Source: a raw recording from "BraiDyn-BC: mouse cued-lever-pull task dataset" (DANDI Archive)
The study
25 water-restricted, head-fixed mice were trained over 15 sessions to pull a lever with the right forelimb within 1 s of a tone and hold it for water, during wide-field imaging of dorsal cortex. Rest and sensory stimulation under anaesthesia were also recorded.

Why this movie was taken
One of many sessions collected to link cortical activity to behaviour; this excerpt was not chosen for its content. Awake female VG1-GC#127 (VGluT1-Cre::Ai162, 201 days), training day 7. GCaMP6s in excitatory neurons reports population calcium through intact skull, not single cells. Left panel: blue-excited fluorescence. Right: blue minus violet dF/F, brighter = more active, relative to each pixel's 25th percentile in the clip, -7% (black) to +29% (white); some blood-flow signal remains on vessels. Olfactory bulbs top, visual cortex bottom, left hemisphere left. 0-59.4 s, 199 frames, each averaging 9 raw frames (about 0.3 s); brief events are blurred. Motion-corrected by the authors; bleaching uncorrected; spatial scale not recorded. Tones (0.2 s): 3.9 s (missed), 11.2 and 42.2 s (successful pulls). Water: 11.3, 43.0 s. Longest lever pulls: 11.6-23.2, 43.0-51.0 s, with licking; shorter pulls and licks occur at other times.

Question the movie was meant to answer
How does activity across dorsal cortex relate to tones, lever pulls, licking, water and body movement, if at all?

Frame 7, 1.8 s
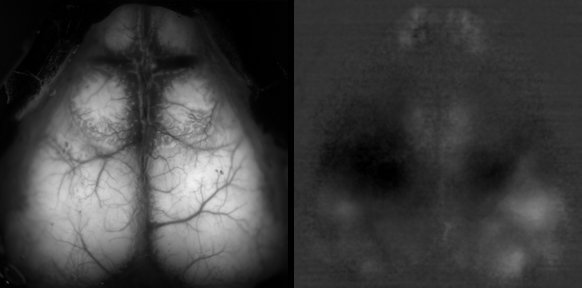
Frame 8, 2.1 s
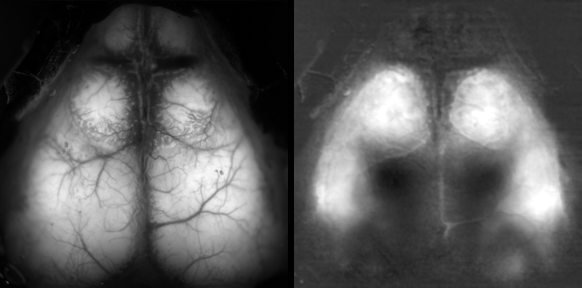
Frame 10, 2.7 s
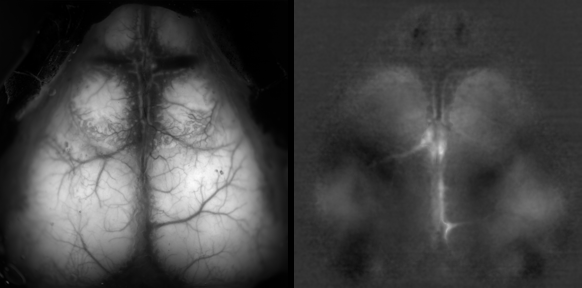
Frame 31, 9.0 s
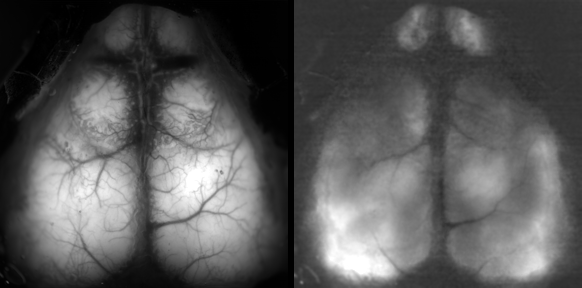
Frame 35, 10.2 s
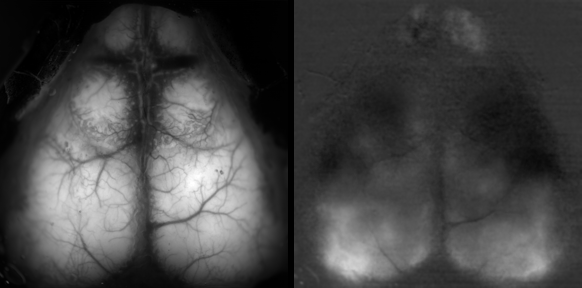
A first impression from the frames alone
All three bursts are preceded by a somatosensory trough with lopsided posterior activity. Seen: at 1.8 s central somatosensory cortex is low while a right posterolateral patch brightens. At 37.2 s somatosensory cortex is very low while visual cortex, strongest on the left, rises. At 42.3 s somatosensory cortex is low while left visual cortex is strongly active. The burst follows each in the very next frame. Inference: the trough may be a permissive low state, like a down state, from which synchronous recruitment rebounds, and posterior activity may be its leading edge. The clip ends at 59.4 s in a similar state (visual cortex active, somatosensory cortex low), which gives a direct prediction for the raw recording. Counterexample: the 34.8-35.4 s trough with right visual activity led only to modest frontal activation.

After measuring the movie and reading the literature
Body-sensing cortex often dips before frontal bursts
In one mouse, body-sensing cortex was unusually quiet just before 9 of 13 abrupt waves of front-of-brain activity, but it was about as quiet before many ordinary licks and lever pulls without a wave, so the dip most likely marks a mouse holding still before it moves; the one-sided activity at the back was not a dependable forerunner.

Tests that could not be run come first: the frames after 59.4 s, 30 Hz timing, video of fine movement, and other mice with bursts. The one matched test that could be run, comparing movement starts with and without a burst, came out against the trough being special.

What is seen: three times in this minute frontal and lateral cortex of both hemispheres lights up within one 0.3 s frame, and each time central somatosensory cortex was at the 7th to 9th percentile just before (3 of 3). The dip is in raw blue fluorescence, so violet subtraction did not make it. Posterior activity was there too, but differed: a growing right posterolateral patch, a weak two-sided visual rise, and a strong left visual activation that began about when the tone sounded.

The same mouse on two other days gave ten more bursts. Six began in the lowest 15% of somatosensory signal, so 9 of 13 overall; the other four began at ranks 0.23 to 0.57. Posterior rise did not repeat (p 0.92 in the new movies), and posterior level was low rather than high. Asymmetry leaned high without passing chance, although two bursts on day 5 look like the first event here. Three other mice gave one burst between them, from rank 0.28. The claim therefore covers one mouse.

My reading is that the trough is the quiet state before movement. Somatosensory signal follows body movement in 6 of 6 movies, and the task demands stillness before tones. Signal was about as low before movement starts without a burst (mean rank 0.17, n=27) as before those with one (0.14, n=7; p 0.27).

Several measurements speak against this. Movement starts had lower signal than other quiet frames in only 3 of 6 movies. Among frames without lick or pull, bursts still favoured troughs: 6 of 55 against 4 of 161 in the two new movies (p 0.002), 4 of 55 against 4 of 161 without tone-linked bursts (p 0.03). Some bursts have no lick or pull soon after. A permissive state remains possible; so does stillness finer than the sensors show. Depth did not predict burst size.

Averaging nine frames could split one event across two bins, so an apparent posterior lead may be part of the burst. Cause and mechanism are untested.

The nearest paper I opened, PMC9671502, already reports a negative phase and reduced movement before lever pulls with limb somatosensory cortex most informative. What is left as new is its timing before abrupt bursts in one mouse. Those bursts share size and anterolateral, bilateral spread with aberrant events in other GCaMP6 lines (PMC5604087), which only electrical recording could decide.

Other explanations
1. Permissive, down-like state with rebound (15-20%). For: quiet-frame excess (b) and bursts without recorded licks or pulls (c). Against: matched test null; depth does not predict size (rho 0.10, p 0.66, n=22); 4 of 13 bursts came from ranks 0.23, 0.40, 0.43, 0.57. No LFP or membrane data, so "down state" is untested.
2. Posterior activity as leading edge (about 5% as a rule; possible for single events). Against: over 13 bursts, posterior rise is at chance (any of four ROIs: rank 0.50, p 0.51; new movies 0.37, p 0.92) and posterior level is low (0.37; new movies 0.27, p_low 0.007). For: asymmetry leans high (posterolateral 0.61, p 0.08; any 0.63, p 0.07; new movies p 0.13 and 0.23); 45.6 and 37.8 s in 127d5 resemble the 2.1 s right patch; in the main movie all 3 bursts fall among the trough frames with higher posterior rise (3 of 17 v 0 of 13), reversed in the new movies (2 of 31 v 4 of 29).
3. Interictal-like events of GCaMP6 transgenics, favoured by quiet (about 25% for what the bursts are; compatible with the main reading). For: large, M2 above half height 1-4 frames, mostly bilateral and anterolateral, 13 in three minutes of one mouse. Against: some follow tone or precede lick/pull, some cover most of cortex, 0.3 s averaging hides the waveform, no electrophysiology.
4. Selection: a sharp rise must start low. Partly true; SS is also low before the largest rises of barrel, visual and SS cortex.
5. Processing: subtraction did not make the dip (raw blue). The 25th-percentile baseline fixes the zero but not the ranks. Averaging nine raw frames can hide the true lead time, so "next frame" and a patch brightening in the last frame may be one event split across bins.

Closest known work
Nearest: PMC9671502 (opened, passages). Same: wide-field calcium in mice before lever pulls, one negative phase from about 5 s, less body movement beforehand, somatosensory-limb cortex generally most informative and visual cortex the latest. Differs: aligned to uncued pulls, not to bursts; stresses motor cortex inhibition.
PMC5604087 (opened, passages and a section): large brief events, >10% dF/F, anterolateral, nearly always bilateral, rarely visual. Differs: Ai162 is not in its incidence table; Slc17a7-Cre;Camk2a-tTA;Ai93 1 of 5; no preceding trough in the parts read.
PMC8285666 (opened, passages): active suppression of orofacial sensorimotor cortex while withholding a lick; differs in area (tongue/jaw) and in being cue-evoked.
PMC10120783 (not opened, abstract): M2 in starting locomotion; no trough in the abstract.
Left as new: only the timing of a somatosensory low before abrupt frontal bursts in one mouse.

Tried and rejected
Rejected: posterior rise and level as precursors, trough depth predicting size, subtraction artefact. Not settled: posterior asymmetry (p 0.07-0.23). Corrected from my first draft: the right posterolateral patch at 1.8 s does brighten (my visual ROI had missed it); lopsided states do occur in the same mouse's other movies; not all main-movie bout onsets start in a trough. A stereotyped left visual response to tones is not established: side and size differ between tones. The prediction for frames after 59.4 s cannot be tested. Literature searches gave no exact match. Limits: ROIs in other mice placed by eye; thresholds chosen after viewing the main movie; patch ROI chosen from the 1.8 s frame; many tests, uncorrected; events not independent.

